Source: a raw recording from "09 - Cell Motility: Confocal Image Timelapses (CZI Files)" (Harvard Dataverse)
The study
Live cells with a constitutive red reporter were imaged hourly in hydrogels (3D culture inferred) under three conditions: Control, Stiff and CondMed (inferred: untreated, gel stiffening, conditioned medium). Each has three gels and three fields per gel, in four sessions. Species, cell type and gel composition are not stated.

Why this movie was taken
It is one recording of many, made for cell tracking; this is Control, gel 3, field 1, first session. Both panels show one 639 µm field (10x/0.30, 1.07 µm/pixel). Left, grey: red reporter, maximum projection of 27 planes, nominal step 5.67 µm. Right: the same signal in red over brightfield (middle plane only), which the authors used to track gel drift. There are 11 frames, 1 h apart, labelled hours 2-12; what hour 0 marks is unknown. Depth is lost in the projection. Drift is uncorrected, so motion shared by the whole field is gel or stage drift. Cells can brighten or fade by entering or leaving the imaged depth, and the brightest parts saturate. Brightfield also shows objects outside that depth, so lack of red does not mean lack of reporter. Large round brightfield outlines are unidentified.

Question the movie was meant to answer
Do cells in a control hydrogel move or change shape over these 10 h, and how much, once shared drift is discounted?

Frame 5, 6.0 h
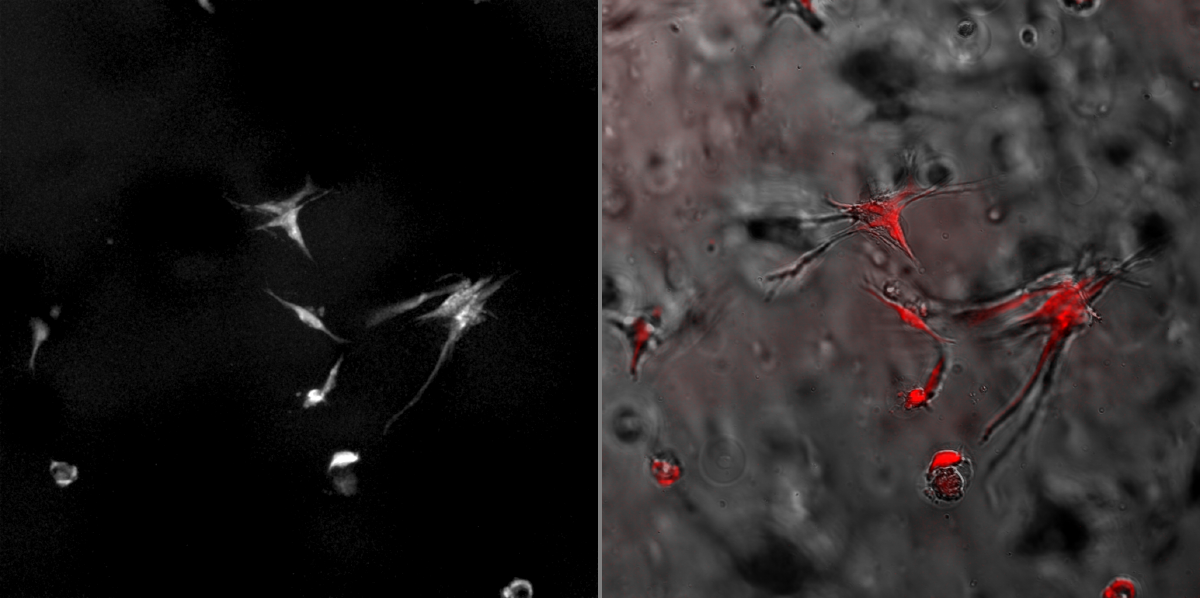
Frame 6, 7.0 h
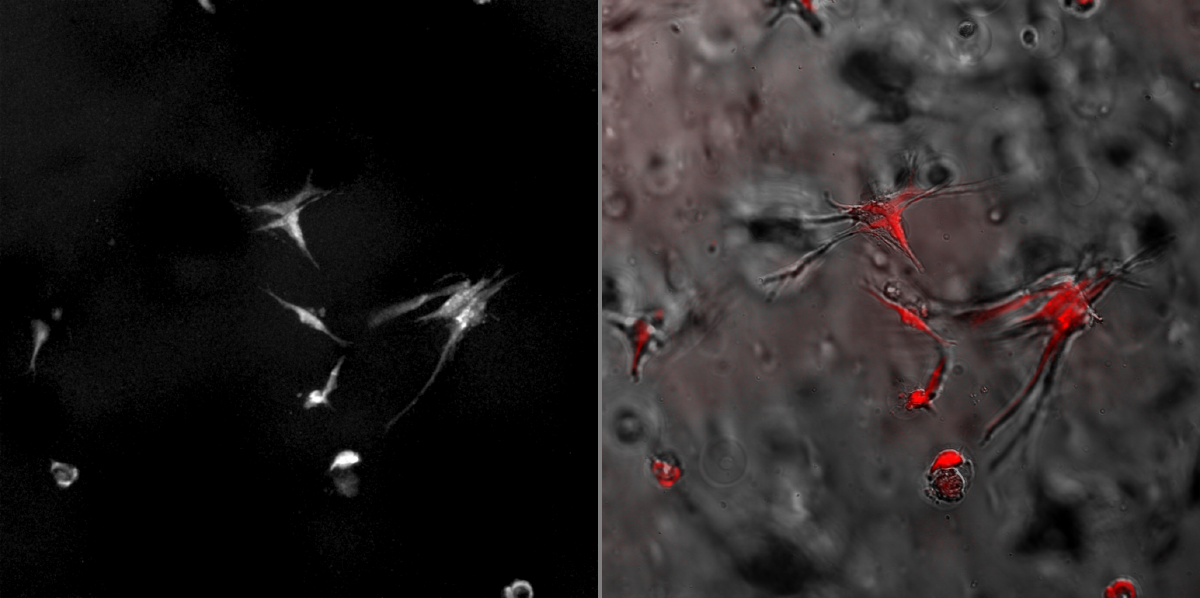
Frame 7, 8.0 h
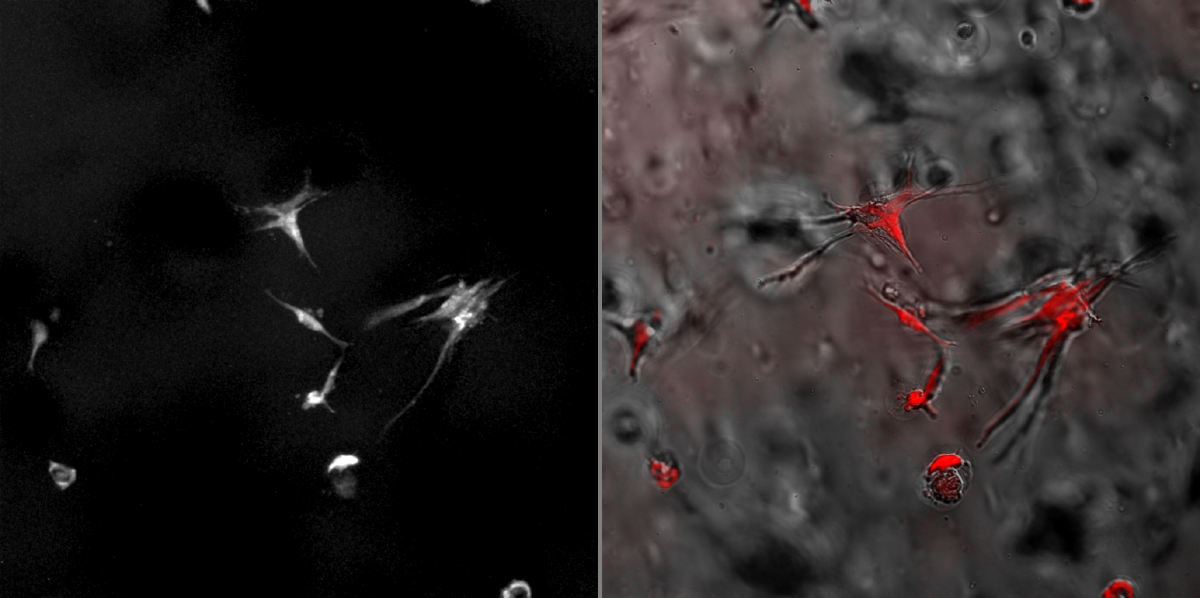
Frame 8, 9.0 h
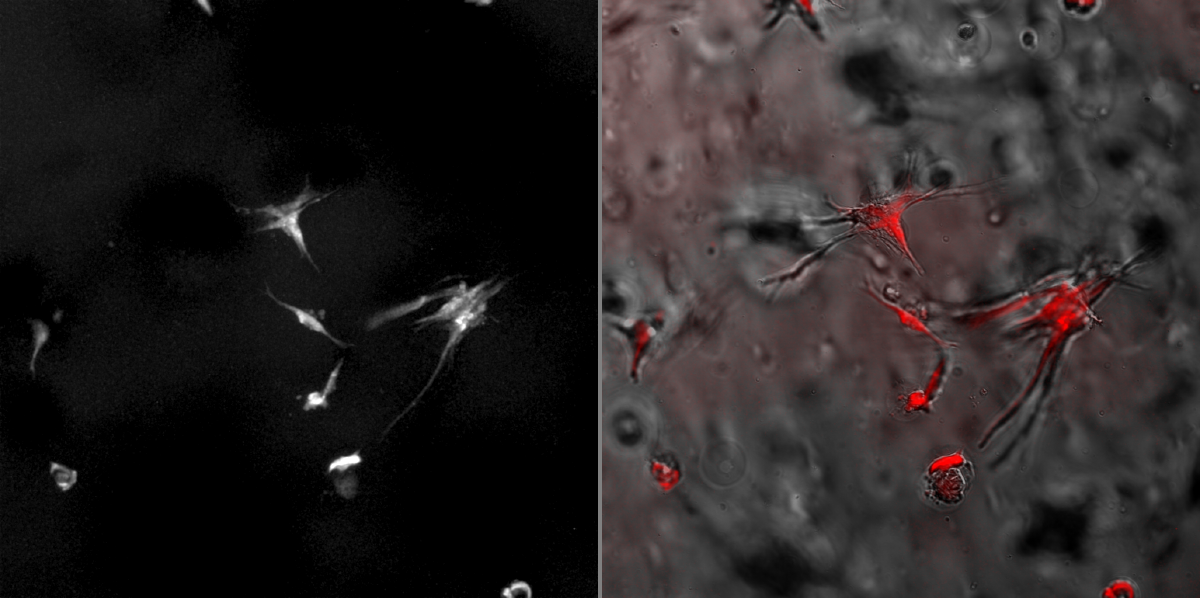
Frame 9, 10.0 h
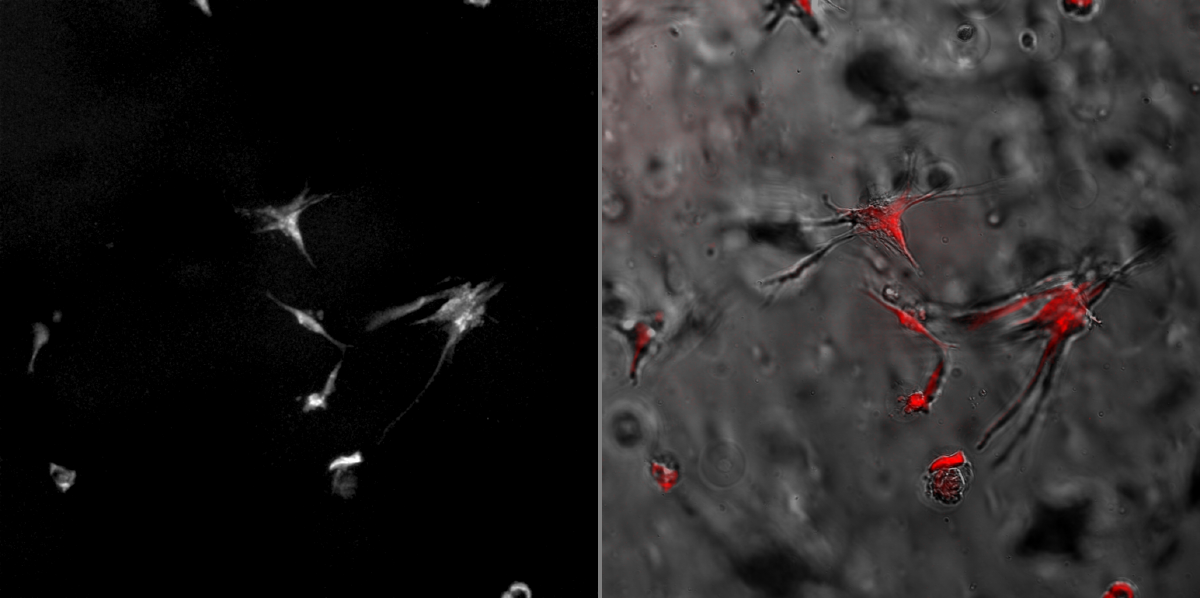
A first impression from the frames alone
A bright cap flattens for hours, then sends a 35-40 µm process along a granular, immobile partner. Seen: the cap turns angular at 6 h, flattens at 8 h and is bar-like at 9 h. A strand of 15-20 µm appears at 10 h and reaches 35-40 µm at 11 h. At 12 h its foot is broader while the cap dims and mottles. The strand first appears in a dim hour, so better detection does not explain it. Established: living fibroblasts can engulf dying cells of their own kind in culture (PMC6796833). Inference: flattening followed by one process on a fixed course fits a live cell spreading over a dying neighbour, with cytoplasm perhaps moving into the foot. It could also be one degenerating cell redistributing its contents, or a tilted cap rotating into view. Engulfment is not shown.

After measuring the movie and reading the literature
Compact cell grows an arm beside granular remnants
In one object in a control gel, a small bright body capping a granular one becomes longer and thinner over a few hours and then shows a new thin arm, 17 µm long at 10 h and about 37 µm at 11 h; whether these are a live and a dead cell, and whether one is engulfing the other, was not tested.

The tests that would settle the biology cannot be run here: there are no z-planes, no nuclear, membrane or death labels, and no frames after 12 h in this recording. What follows concerns one object.

Near the bottom of this control field a compact, very bright body caps a larger, dim, granular one. Both lie inside one round outline about 57 µm across. After removal of a shared drift reaching 17 µm, the cap keeps its shape from 2 to 7 h (about 30 by 16 µm), then lengthens and thins to about 37 by 10 µm by 10-12 h. Hours 2, 10 and 12 are similarly dim, so brightness does not explain it.

A strand then becomes visible on the left of the granular body: not detected at 9 h, 17 µm at 10 h, about 37 µm at 11 h, still there at 12 h. Artificial strands were recovered in 8 of 8 earlier frames. The main observation is confirmed. Three details change: the 6 h 'angular' step is not measurable, the 12 h cap dimming is mostly shared with other cells, and the partner shifts 2-3 µm from 10 h while the outline shifts 1-2 µm. At the highest threshold the cap's length falls at 12 h.

Maximum projection limits all this. It could place a strand lying above or below the granular body 'along' it, and a strand along the optical axis under the saturated cap would be hidden until it swung out. Growth from 17 to 37 µm and cap lengthening argue against pure rotation but do not exclude it.

The simplest reading is a live cell in a gel pocket, spreading beside granular remnants. The whole sequence repeats in 0 of 5 other movies. Of 4 comparison objects followed by eye, 3 change processes; of the 3 with granular material, one has arms bordering it, one points its arm away and one makes none. A fourth re-spreads with no such partner. A corpse is therefore not needed for a process, which weakens the engulfment reading. The granular body is not enclosed and its relative red level is flat. A single partly degenerating cell remains possible. Transfer of cytoplasm cannot be tested because the cap saturates.

The record says nothing of this, and no source paper was found. Nearest is PMC6796833, where fibroblasts reach, pull and wrap labelled dead peers; protrusion in degradable gels is also known (PMC3857815). What is left is one well-timed event, probably ordinary spreading in a confined pocket.

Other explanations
1. One cell, partly degenerating or blebbing, moving its cytoplasm (about 18%). For: one outline surrounds everything; a static capped granular object exists in Stiff Gel2 Image2. Against: directed thin process and progressive elongation look like live protrusion. Not testable here.
2. Early wrapping or engulfment of a dying neighbour (about 11%). For: in projection the process follows the granular body's side and broadens at its foot; in 1 of 3 comparison objects with granular material, bright arms border it. Against: in 1 of 3 the arm points away and 1 of 3 makes no arm; the body is not enclosed and its red level relative to a reference pair is flat (0.047-0.056).
3. Rotation of a tilted cap, or a strand hidden along the optical axis swinging into view (about 10%). For: maximum projection with a saturated cap could hide an axial strand; the partner shifts 2-3 µm. Against: about 150 µm of depth is projected, the cap lengthens as well as narrows, and strand length doubles from 10 to 11 h.
4. Drift, display or detection artefact (about 1%): opposed by registration, brightness-matched hours and 8 of 8 spike-ins.
Cytoplasm transfer into the foot: not testable, as the cap saturates in every frame and its loss is mostly global.

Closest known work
Nearest: PMC6796833 (opened): live L929 fibroblasts send pseudopods that touch and pull labelled necroptotic L929 cells, then wrap them in a cup; NIH3T3 also engulf dead peers. Same: extension toward a neighbour. Differs: identified dead cells, pulling and uptake; here neither death nor uptake is shown. What is left as new is only one hourly sequence of flattening followed by one arm beside a granular body in a hydrogel.
PMC6695441 (passages opened): many normal cell lines, fibroblasts included, internalise dead cells; here nothing is internalised.
PMC3857815 (passages opened): protrusion and migration of fibroblasts and HT-1080 in degradable PEG gels, drift subtracted; same kind of 3D protrusion, no granular partner in the passages read.
PMC6170409 (passages opened): stromal cells modify or degrade pericellular gel; no such process in the passages.
PMC11390485 (passages opened): hair-follicle stem cells clear adjacent corpses; tissue setting.
PMC7262594 (abstract only): macrophages use two engulfment modes.

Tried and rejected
Shared drift (measured and removed). Brightness swings as the cause of thinning or strand appearance. Cytoplasm-transfer budget: saturation makes it unusable. Control-cell shape noise: one box returned nothing and two others changed with dimming, so no independent shape control was obtained; the cap's own 2-7 h values serve as noise estimate. Threshold lengths in other movies jump in dim hours, so comparisons there are by eye.

